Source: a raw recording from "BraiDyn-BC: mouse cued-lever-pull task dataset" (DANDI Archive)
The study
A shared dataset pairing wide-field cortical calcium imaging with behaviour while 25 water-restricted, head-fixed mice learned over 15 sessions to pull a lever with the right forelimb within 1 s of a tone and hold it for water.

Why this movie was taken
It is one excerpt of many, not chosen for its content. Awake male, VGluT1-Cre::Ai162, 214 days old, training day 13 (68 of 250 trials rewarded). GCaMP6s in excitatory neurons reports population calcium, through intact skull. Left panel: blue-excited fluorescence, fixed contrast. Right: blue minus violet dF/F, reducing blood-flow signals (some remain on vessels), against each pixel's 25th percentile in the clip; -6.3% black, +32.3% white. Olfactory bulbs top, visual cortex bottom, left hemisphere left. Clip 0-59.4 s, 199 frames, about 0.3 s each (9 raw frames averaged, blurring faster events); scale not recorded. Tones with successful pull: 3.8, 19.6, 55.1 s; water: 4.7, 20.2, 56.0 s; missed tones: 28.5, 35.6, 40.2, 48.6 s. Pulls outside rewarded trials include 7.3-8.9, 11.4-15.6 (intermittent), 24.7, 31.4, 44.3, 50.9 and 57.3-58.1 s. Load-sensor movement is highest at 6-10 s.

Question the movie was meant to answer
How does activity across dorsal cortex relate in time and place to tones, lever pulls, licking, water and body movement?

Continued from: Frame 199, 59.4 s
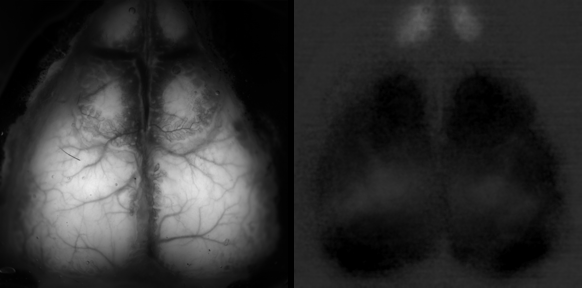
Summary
Excitatory neurons across the dorsal cortex alternate between shared bursts and quiet periods, probably as thalamic, neuromodulatory and callosal inputs rise and fall together. GCaMP6s smooths their firing into regional calcium. In several episodes, frontal motor and lateral, probably whisker and mouth, areas ignite on both sides within about 0.3-0.6 s (3.3, 4.5, 15.0, 24.6, 35.4, 55.8 s). Activity then usually passes to central, probably limb and trunk, somatosensory cortex and often to posterolateral areas, before collapsing below reference (14.1, 17.1, 27.0 s). The 24.6-27.0 s cycle takes about 2.4 s.

The order varies. The 3.3 s burst dies without reaching a central phase, central areas join almost at once at 11.4 s, lateral cortex leads with little frontal rise around the 20.1 and 31.4 s pulls, left visual cortex precedes the motor burst at 55.5 s, and frontal and visual cortex go quiet around a lingering central band at 59.4 s. Frontal and face-related areas can stay active for seconds while central cortex is low (39-43 s). The olfactory bulbs follow a later time course, often brightening about 1 s after cortical bursts.

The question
The movie answers partly. Central somatosensory cortex follows body movement closely: its 2 s averages correlate at about 0.9 with the load sensor, against about 0.1 for frontal cortex. Frontal bursts share their averaged frame with five pull onsets (4.6, 11.4, 15.0, 24.7, 55.9 s), ahead of logged licks in the two rewarded cases, but a frontal burst is neither sufficient nor necessary. Two of the strongest (3.3, 35.4 s) have no logged pull or lick, and the pulls at 7.3-8.9, 13.0, 57.3 and 58.1 s come as frontal cortex falls or sits low. The rewarded 20.1 s pull has only a weak frontal rise. Missed tones bring no sharp burst that starts after them, though weak lateral activity grows after 28.5 and 40.2 s, and frontal and lateral cortex rise 0.9 s after 48.6 s. Water does not sustain frontal activity, which is near reference by 5.7 and 57.0 s. Bursts are bilateral without a consistent left bias, so right-forelimb command is not isolated. Facial movement and arousal are not recorded here, licks mostly coincide with pulls, and only three trials succeeded.

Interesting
1. Frontal bursts also occur without lever or lick contact (3.3, 35.4 s), and the second still runs the motor-to-sensory sequence. They could be arousal-linked, withheld actions, or follow unlogged face movement; in two other clips of this mouse, from days 7 and 9, every comparable frontal peak fell within about 0.3 s of a pull. I am confident of the dissociation, not of its cause. Aligning unaveraged data to face video and pupil size, then silencing frontal cortex, would test this.

2. The bulbs brighten after several bursts (12.0, 16.2, 25.5, 36.3 s), peak late in vigorous movement (9.0 s) and stay below reference while the body is still (38-44 s). In other awake mice, mitral and tufted cell activity can be predicted from sniff timing (PMC3610170), so bouts of sniffing may accompany or follow movement. I am moderately sure of the timing, less of sniffing; a nasal pressure sensor, with nostril block, would test it.

3. Left-dominant visual cortex surges at 55.5 s, after the tone but before the logged pull and licks. The weaker paired posterolateral patches around the successful tones (3.9, 18.6, 54.6 s) also surround a missed one (48.6 s), so they probably do not mark success. Confidence in any attentive role is low. Comparing pre-tone and pre-pull activity in hits and misses across all 250 trials would test it, with eye video and retinotopic mapping to confirm the area.

